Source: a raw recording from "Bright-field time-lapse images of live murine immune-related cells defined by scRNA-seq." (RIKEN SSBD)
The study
Single live mouse cells were filmed in bright field (Nikon Ti2-E inverted microscope, 20x objective), then isolated by an automated cell picker and profiled by single-cell RNA sequencing, which gave each cell its type. One set covers three cell lines (T cell, leukemia, hematopoietic progenitor); the other covers primary peripheral blood mononuclear cells (CD4+ T, CD8+ T and B cells).

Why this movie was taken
It is one of many single-cell recordings in the blood-cell set, not chosen for any event. It is centred on one primary CD8+ T cell; any other cell in view is of unknown type. Greyscale transmitted light, one focal plane, no reporter: brightness is optical contrast and depends on focus. 30 frames, 1 min apart, 0 to 29 min. The field is 32 x 32 µm, enlarged 4x (bicubic) from 100 x 100 pixels, 0.08 µm per pixel as shown, with fixed contrast and no frames dropped or averaged. The crop appears re-centred on the cell in each frame (inferred), so travel cannot be read from position and neighbours may shift because the crop moves. No treatment or control is recorded; medium, temperature and substrate are unknown.

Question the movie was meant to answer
What do the shape, outline and internal texture of this cell look like over 29 min, and do they change?

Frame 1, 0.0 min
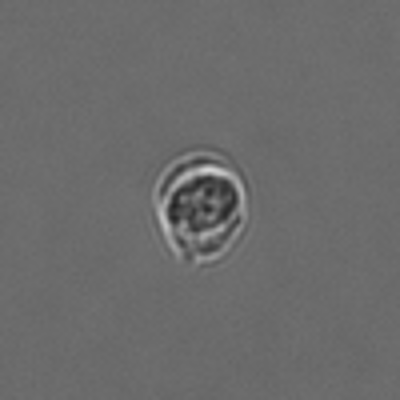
A primary mouse CD8+ T cell occupies the centre of the field, but it may not be alone. In a resting cell of this type, a nucleus packed with condensed chromatin fills much of the volume, and a thin cytoplasm holds the mitochondria, the centrosome and a few vesicles. Beneath the membrane, an actomyosin cortex sets the shape: even tension keeps the cell round, while local actin assembly or cortical weakening pushes out a lamellipodium or bleb. T cells use such polarity to crawl and scan other cells for antigen. No stimulus is recorded, so the movie probes how far the cell changes shape on its own over 29 min before its RNA is sequenced.

The combined outline is about 7 by 9 µm, with one end tapered and notched. It looks like two rounded outlines of about 6-7 µm, offset by roughly 1.5 µm, because a rim crosses the interior on each side. The dark, mottled centre would then be where two bodies overlap, not simply the nucleus, and the paler crescents would be the parts of each that stick out. The second body could be another cell, a cell ghost or a folded lobe of the T cell itself. One frame cannot decide, nor show whether the cell is moving.

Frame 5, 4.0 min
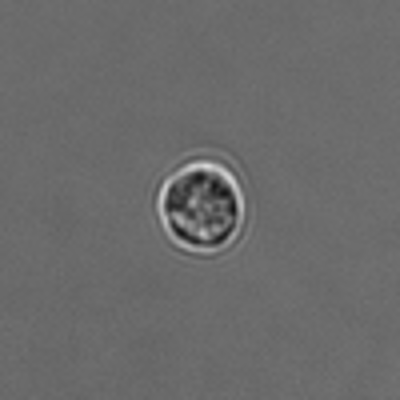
The T cell probably starts out with a second rounded body against it and separates from it or loses it within 4 min. At 1 min a translucent, textured disc about 7 µm across extends 3.5 µm beyond the denser cell, and its hidden edge can still be followed across the T cell's interior, as at 0 min. A true bleb that size would nearly double the cell's volume, yet the T cell stays about 7 µm wide. Another cell or a thin ghost lying over or under it therefore fits better than a protrusion, though a flat, folded lobe is not excluded. Because the pair shifts together about 7 µm per minute against the faint fixed background, the second body is being carried along and is probably stuck to the T cell.

At 2 min the disc is fainter and sits more to one side, at 3 min only a ragged, streaked sheet remains, and by 4 min it is gone, leaving a nearly round cell. The companion may be leaving focus, detaching or collapsing. The sheet at 3 min could equally be an actin-rich ruffle of the T cell drawn in by myosin tension, so this is not a clear case of the cell protruding and retracting.

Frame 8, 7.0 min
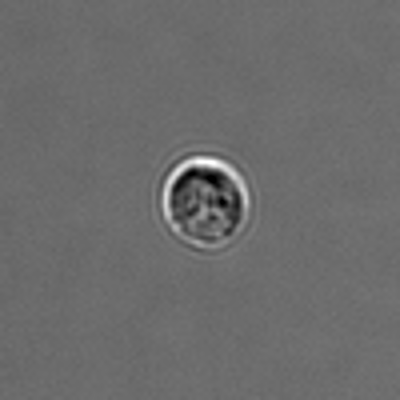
The T cell now carries a fainter, thinner lobe, which is gone within two minutes. At 5 min a smooth, nearly transparent lobe reaches about 2-2.5 µm beyond the body. It is fainter by 6 min, when a knob about 1 µm long appears on the opposite side, and both are gone by 7 min, leaving the cell about 7 µm across.

Unlike the disc at 1 min, this lobe shows no edge crossing the cell's interior, so a thin extension of the T cell itself is more likely here. It lies on the same side, though, and a remnant of the earlier body is possible. A thin actin-driven lamella fits its flatness, and a small bleb filled with cytosol would look similar; actin and myosin probably draw it in. The lobe trails the cell's travel, so it is not pulling the cell forward. The knob could be a separate small bleb or passing debris; one frame cannot decide. Neither end lasts, so stable polarity is not evident.

The internal mottling rearranges every minute, perhaps because the nucleus and organelles shift or the whole cell rolls, though focus contributes.

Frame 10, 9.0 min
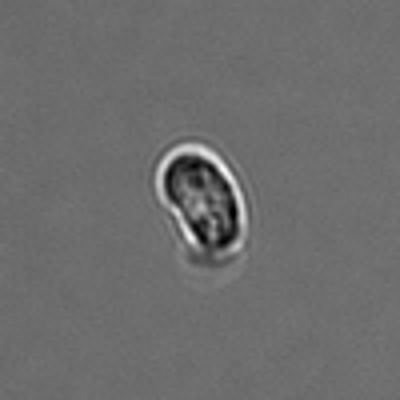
The T cell now breaks symmetry through its whole body, not just at its edge. At 8 min it is still round, about 7 µm across, but its outline opens at one small patch, perhaps a local cortical weakening or a protrusion just starting. By 9 min the body has stretched to about 9 by 6 µm, and a faint, thin lobe spreads about 3 µm beyond one end, roughly a sixth of a turn from that patch. Either a new site took over or the cell rotated.

The broad, nearly transparent lobe, denser at its base, fits an actin-driven lamellipodium slightly better than a bleb. One flank is indented, probably where the cortex contracts, and the rounded opposite end could be the rear. Since the nucleus fills much of such a cell, it has probably elongated or turned too.

Against the faint fixed background the cell is travelling 5-7 µm per minute, and the lobe points within about 25 degrees of that heading. This resembles the front-rear shape of crawling T cells, but one frame cannot show that the shape lasts, and the cell was already travelling while round, so the lobe is not needed to explain the movement.

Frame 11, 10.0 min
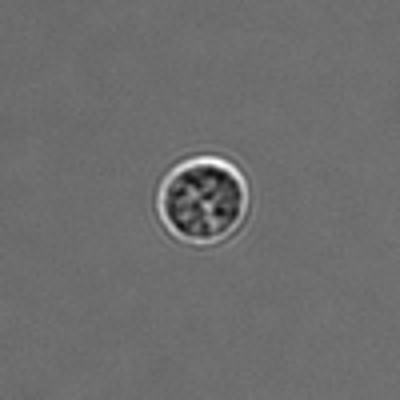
The T cell loses its front-rear shape within a minute, so the whole-body polarity at 9 min was transient, like the thin lobe at 5 min. By 10 min the lobe and the flank indentation are gone, and the cell is nearly round, about 7 µm across, with an unbroken outline. Lobe actin probably disassembled while cortical tension evened out around the cell; elastic recoil of the nucleus may have helped. A stretched cell tipped on end could also look round, but it should then appear about as narrow as its earlier 6 µm width, so true rounding is more likely.

Dark patches now spread across almost the whole cell, consistent with a nucleus that has relaxed to fill it, though organelles and focus also contribute.

Thin lobes at 5 and 9 min were each followed by rounding. The cell seems able to start a protrusion but not to sustain it, perhaps because adhesion is weak or no guiding signal is present. Yet it keeps shifting about 5 µm per minute against the background as the lobe disappears, so its travel does not depend on holding this front. Two episodes are too few to call a rhythm.

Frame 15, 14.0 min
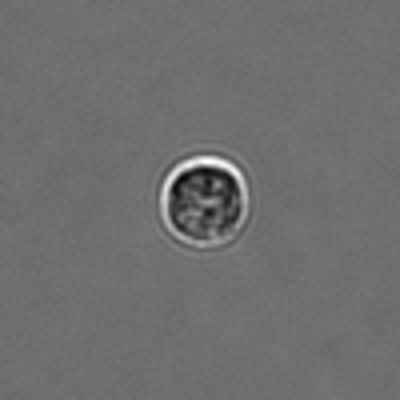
The T cell stays in its rounded state, with cortical tension holding it about 7 µm across and no broad lobe in any frame from 10 to 14 min. This is its longest pause in protrusion so far, and no lobe appears near 13 min, as a repeat of the 4 min interval between 5 and 9 min would predict.

The cell still travels while round, about 20 µm in total against the faint fixed background, apart from a slow minute at 11-12 min. Movement without a visible front suggests that it is loosely attached and carried or rolling, though a protrusion hidden beneath it is possible. Rolling without slipping at 5 µm per minute would turn it about a quarter of a turn each minute.

The cortex is not quite uniform. The outline is slightly angular at 11 min, has a low shoulder at 12 min and is peaked with a second blunt corner at 13 min, all under about 1 µm, before smoothing by 14 min. These are probably brief local differences in contractility or actin assembly. At 14 min the rim is faint and grainy at one patch, but it is usually faintest on this side of the cell, so optics add to the effect.

The interior rearranges every minute while the outline barely changes, which favours rolling or organelle movement over whole-cell deformation, although focus may contribute.

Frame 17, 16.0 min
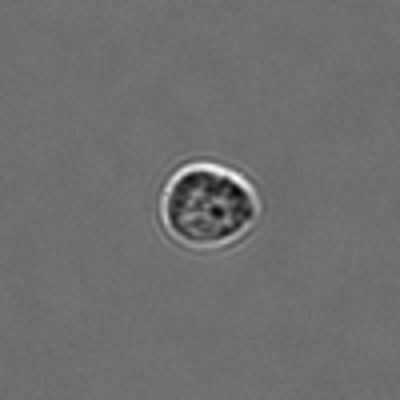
The T cell ends its rounded pause by tapering its whole body toward one side. It is still round, about 7 µm across, at 15 min, though one stretch of its rim is weak and slightly kinked. By 16 min it measures roughly 8 by 7 µm, with a blunt point near that stretch and a flattened, faintly notched flank beside it. The weak patch at 14 min lay farther around the cell, so the site shifted or the cell turned.

Unlike the translucent lobes, this point is filled with dark, textured material almost to its tip. That argues against a fresh bleb or thin lamellipodium and suggests that cortical contraction is squeezing the nucleus or organelles toward it. The point lies about 50 degrees off the direction in which the cell is shifting, on the leading half, which fits an early front slightly better than a contracted rear. If the cell is being carried passively, its heading says little about its own polarity.

A compact dark spot about 1 µm wide is now distinct, perhaps a nucleolus, chromatin clump or vesicle brought into focus.

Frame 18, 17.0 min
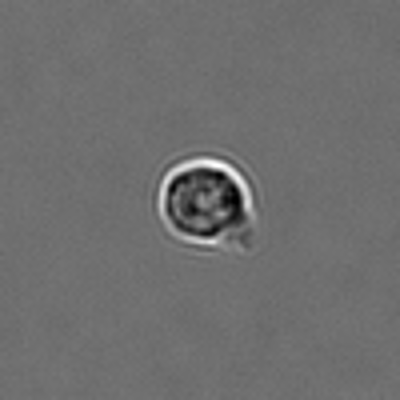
The T cell now pushes out a new protrusion close to the taper seen at 16 min, while the body behind it rounds up again. The blunt point has gone by 17 min. A faint, ragged tuft reaches about 2 µm beyond a body roughly 7 µm across, through an approximately 3 µm gap in the rim and about an eighth of a turn from the former tip. This makes the taper more likely an early front than a contracted rear, unless the cell turned between frames.

Unlike the smooth lobe at 5 min, the tuft is uneven and streaked, more like the folded sheet at 3 min. That fits an actin-rich ruffle better than a fresh bleb, though a collapsing bleb could also look creased. One frame cannot show whether it is growing or already retracting. Dark material wedges toward its base, probably cytoplasm or organelles, while the rest of the cortex holds the body round.

The compact spot is no longer distinct, so rolling, organelle movement or focus remains possible.

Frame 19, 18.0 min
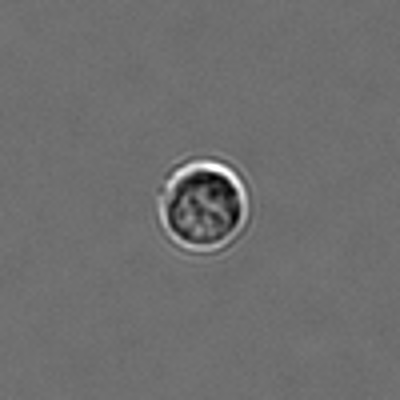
The T cell withdraws the ragged tuft within a minute and rounds up again, so the taper at 16 min led to no lasting front. By 18 min the rim is closed where the tuft stood, and the body is nearly circular, about 7 µm across. The actin in the tuft probably disassembled as myosin tension drew the membrane in. Rolling could instead have carried the tuft above or below the body, out of view.

The cortex is still uneven: almost opposite the former tuft, the rim breaks and steps slightly inward, with a dark speck under 0.5 µm at the gap. This could be a new weak spot, a tiny protrusion or a membrane fold, and similar openings have not reliably predicted where a lobe forms.

Inside, dark patches now lie between paler bands, perhaps chromatin clumps in a relaxed nucleus, and a compact spot is distinct again. Whether it is the one seen at 16 min is unknown, since rolling and focus also alter this texture.

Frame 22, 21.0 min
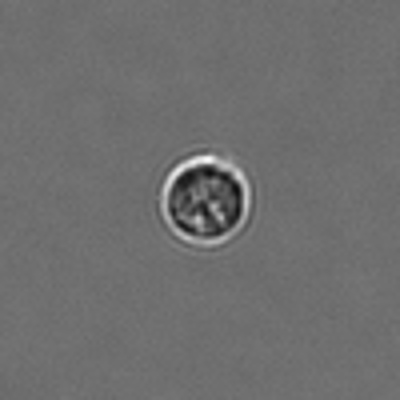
The T cell returns to its rounded state, and the weak spot at 18 min seals without producing a visible lobe. By 19 min the rim is continuous and the body is about 7 µm across, and it stays that way at 20 min apart from a slight flattening on one side. Cortical actin probably reassembled across the gap, or a small fold was drawn in, although rolling could have carried the site out of view.

By 21 min a new irregularity appears about a third of a turn away: the rim steps inward slightly, and a faint wisp reaches less than 1 µm beyond it. This could be a small ruffle or bleb starting, or one already retracting. It again suggests that activity moves between sites instead of building one stable front, unless the cell turned.

The interior changes from broad bands at 20 min to a dark wedge between paler patches at 21 min, while the outline hardly deforms. That again fits rolling or organelle movement, with focus or motion blur possibly contributing.

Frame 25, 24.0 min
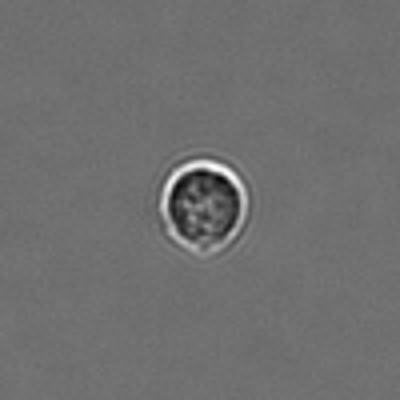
The T cell abandons the site of the 21 min wisp and builds a small point almost opposite it. By 22 min the wisp is gone, probably retracted or rolled out of view, and the outline has only a blunt corner. At 23 min the rim flattens and kinks slightly at one patch, and by 24 min the cell comes to a point close by, measuring about 8 by 7 µm with a slightly notched flank.

The rim at 23 min is no fainter than usual on that side, so a local cortical weakening before the point is not shown here, unlike the weak stretch at 15 min that came before the taper. The dark body stays nearly round and the tip holds paler material. The nucleus has therefore probably not been squeezed into it, unlike the dark-filled taper at 16 min. Cytoplasm behind a small actin-driven front or an early bleb would fit. The point is on the leading half of the cell's travel, about 45 degrees off its heading, which makes a contracted rear less likely unless the cell is simply being carried; one frame of the point cannot decide.

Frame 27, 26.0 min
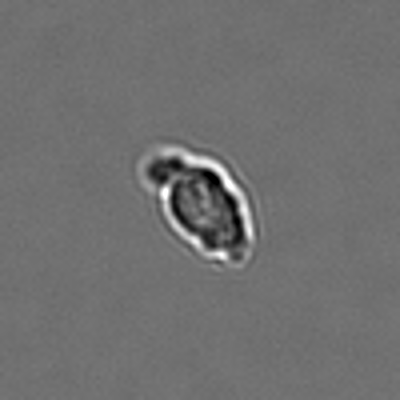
The T cell now makes its strongest whole-body deformation so far, going from nearly round to about 11.5 by 6 µm within a minute. At 25 min the body is still round, about 7 µm across, but the 24 min point is gone. About an eighth of a turn away, the rim opens and flattens, with a faint veil and a thin spike reaching roughly 1.5 µm outward, perhaps a ruffle edge or retracting membrane.

By 26 min a dark knob about 2.5 µm wide projects from the opposite end, set off by a notch on one flank, while a smaller tip lies on the spike's side. Against the fixed background the cell has just made its longest step, about 12 µm, and it is stretched along that path: the spike and small tip lead and the knob trails. This makes the knob more likely a uropod-like rear, or a bleb at the rear, than a front, although passive carriage would loosen that link. Actomyosin contraction probably narrows the middle and drives cytoplasm and organelles into the knob; the oval mottled body suggests the nucleus has elongated too. The knob's continuous rim makes attached debris less likely.

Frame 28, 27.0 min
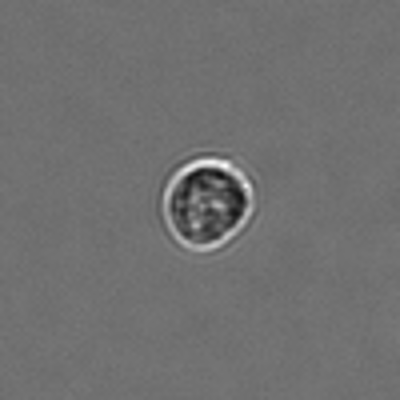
The T cell reverses its largest deformation within a minute, so even this strongly stretched shape did not become a stable front-rear axis. By 27 min the knob, smaller tip and flank notch are gone, and the body is about 7 by 7.5 µm. It is wider than the 6 µm waist at 26 min, so tipping on end alone does not explain the change. The cortex probably regained even tension and pushed the knob's contents back into the body, helped by elastic recoil of the nucleus.

No detached fragment is visible, which favours reabsorption of the knob over shedding. Since the knob trailed the cell's travel, this fast recovery fits a retracting bleb or a brief rear contraction better than a settled uropod. The cell moves another 5-6 µm on the same general course while it rounds, so its travel again outlasts its polarity.

Mottling again fills the cell, as after the rounding at 10 min, consistent with a relaxed nucleus. The cortex is not quite uniform: one flank is flattened beside a blunt corner, and the nearby rim has slight kinks, perhaps residual contraction or folded membrane.

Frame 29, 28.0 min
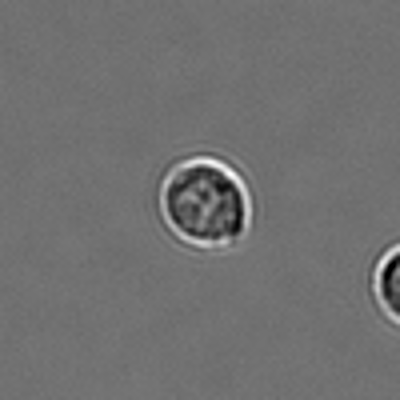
The T cell keeps its rounded state, about 7 µm across, while its cortex becomes uneven at a new place. The flank that was flattened at 27 min bulges out to a corner by 28 min, where the rim is interrupted for about 1.5 µm. The earlier kinks have smoothed. Tension has probably evened out there while the cortex weakens or a small protrusion starts at the gap, though rolling could also have moved these features. The corner faces the direction of travel, as the spike did at 25 min. The rim is usually faintest on this side, and earlier gaps have both sealed and preceded protrusions, so this one predicts nothing.

Dark material now lies along the rim up to the gap, with pale branching bands between patches elsewhere. The nucleus or organelles have probably shifted or turned, with focus contributing.

A second cell of unknown type enters the field, its edge about 10 µm away. The T cell has moved about 9 µm in this minute against the fixed background, enough to bring a neighbour into view without that neighbour moving. They do not touch, so contact cannot explain the gap.

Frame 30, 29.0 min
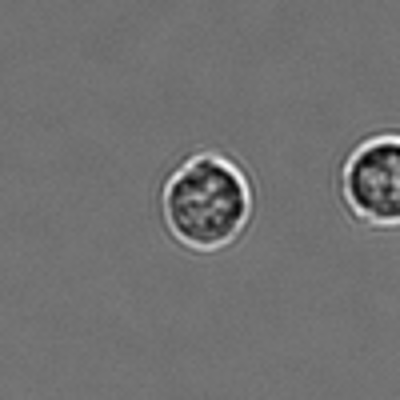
The T cell closes the gap seen at 28 min and comes to a blunt point nearly opposite it, so its activity switches sides again unless it turned. By 29 min it is about 8 by 7 µm, with a flattened flank beside the point and dark material reaching almost to the tip, as at 16 min. The cortex is probably contracting along that flank. The point trails the cell's travel, so a contracted rear is somewhat more likely than a new front.

The neighbour holds its place against the background to within about 0.3 µm while the T cell moves about 8 µm past it, so the T cell is the one travelling. They remain about 7 µm apart. The neighbour's rim also has a small gap, so such irregularities are not unique to this T cell.

Across 29 min, the T cell covers about 200 µm along a nearly straight path while it repeatedly deforms and recovers without sustaining one front. Its speed of about 7 µm per minute alone fits swimming: human naive T cells move about 6 µm per minute when unattached and 14 when crawling on ICAM-1 with chemokine (PMC10562802). Holding course while round, however, points more to a weakly attached cell carried or rolled by fluid.

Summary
A CD8+ T cell's shape reflects a balance between its actomyosin cortex, which rounds it, and local actin assembly or cortical weakening, which lets it protrude. The large nucleus probably fills much of the interior and must deform with the body. At 0-1 min a second round body probably overlapped the cell and moved with it; it faded, and only a ragged sheet was left at 3 min. Afterwards the cell repeatedly broke symmetry and recovered with no partner visible. Thin lobes appeared at 5 and 9 min, the last on a body stretched to about 9 by 6 µm. From 10 to 15 min the cell stayed about 7 µm across. It tapered at 16 min, showed a ragged tuft at 17 min and was round by 18 min. After small wisps and points at 21-25 min, it stretched to about 11.5 by 6 µm at 26 min, with a dark knob at its trailing end, and recovered by 27 min. At 29 min it was pointed again. Throughout, it travelled about 7 µm per minute along a nearly straight path of about 200 µm, even while round. Cortical tension probably drove each recovery; no front lasted.

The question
Partly answered. The cell is mostly round, about 7 µm across, with a mottled interior, and both outline and texture change. At 10 min it is nearly circular and unbroken; at 0 min its outline is doubled, probably by a second body; at 17 min it carries a ragged tuft; at 26 min it is elongated, knobbed and notched; at 29 min it is blunt-pointed. Changes come and go, with no steady trend. The outline changes are clear, but the rim is always faintest on one side, so faint patches there are weak evidence of cortical change. The texture changes are also clear, but their cause is not: rolling, nuclear or organelle movement and focus are mixed in one plane. A CD4+ T cell of the same set that stayed in place changed its texture about as fast, so travel is not required. One-minute sampling cannot order the steps within a protrusion.

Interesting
1. The cell travels about 200 µm almost straight without a lasting front, passing a neighbour that stays still. The travel is well supported; its cause is not. In other recordings of this set a CD8+ T cell that stayed round, and a B cell for its first 8 min, moved the same general way, which favours fluid drift or rolling. But several deformations from 9 to 28 min faced the heading, as a weakly crawling or swimming cell might show. Add inert beads to measure flow, and compare an uncoated surface with ICAM-1 plus chemokine in uncropped fields.

2. The cell makes thin, translucent projections (5, 9 min) and dark-filled ends (16, 26 min). Thin actin fronts or blebs may differ from contractions that push organelles outward. The visible difference is fairly certain, the mechanism is not. Image F-actin, myosin and membrane every few seconds, with Arp2/3 or myosin inhibitors.

3. The body recovers from its 26 min stretch by 27 min, and mottling again fills it. The nucleus may deform and spring back, but its boundary is unlabelled, so confidence is low to moderate. Image a DNA dye and membrane marker in 3D, which would also separate rolling from internal movement and identify any second body, and perturb lamin or myosin.

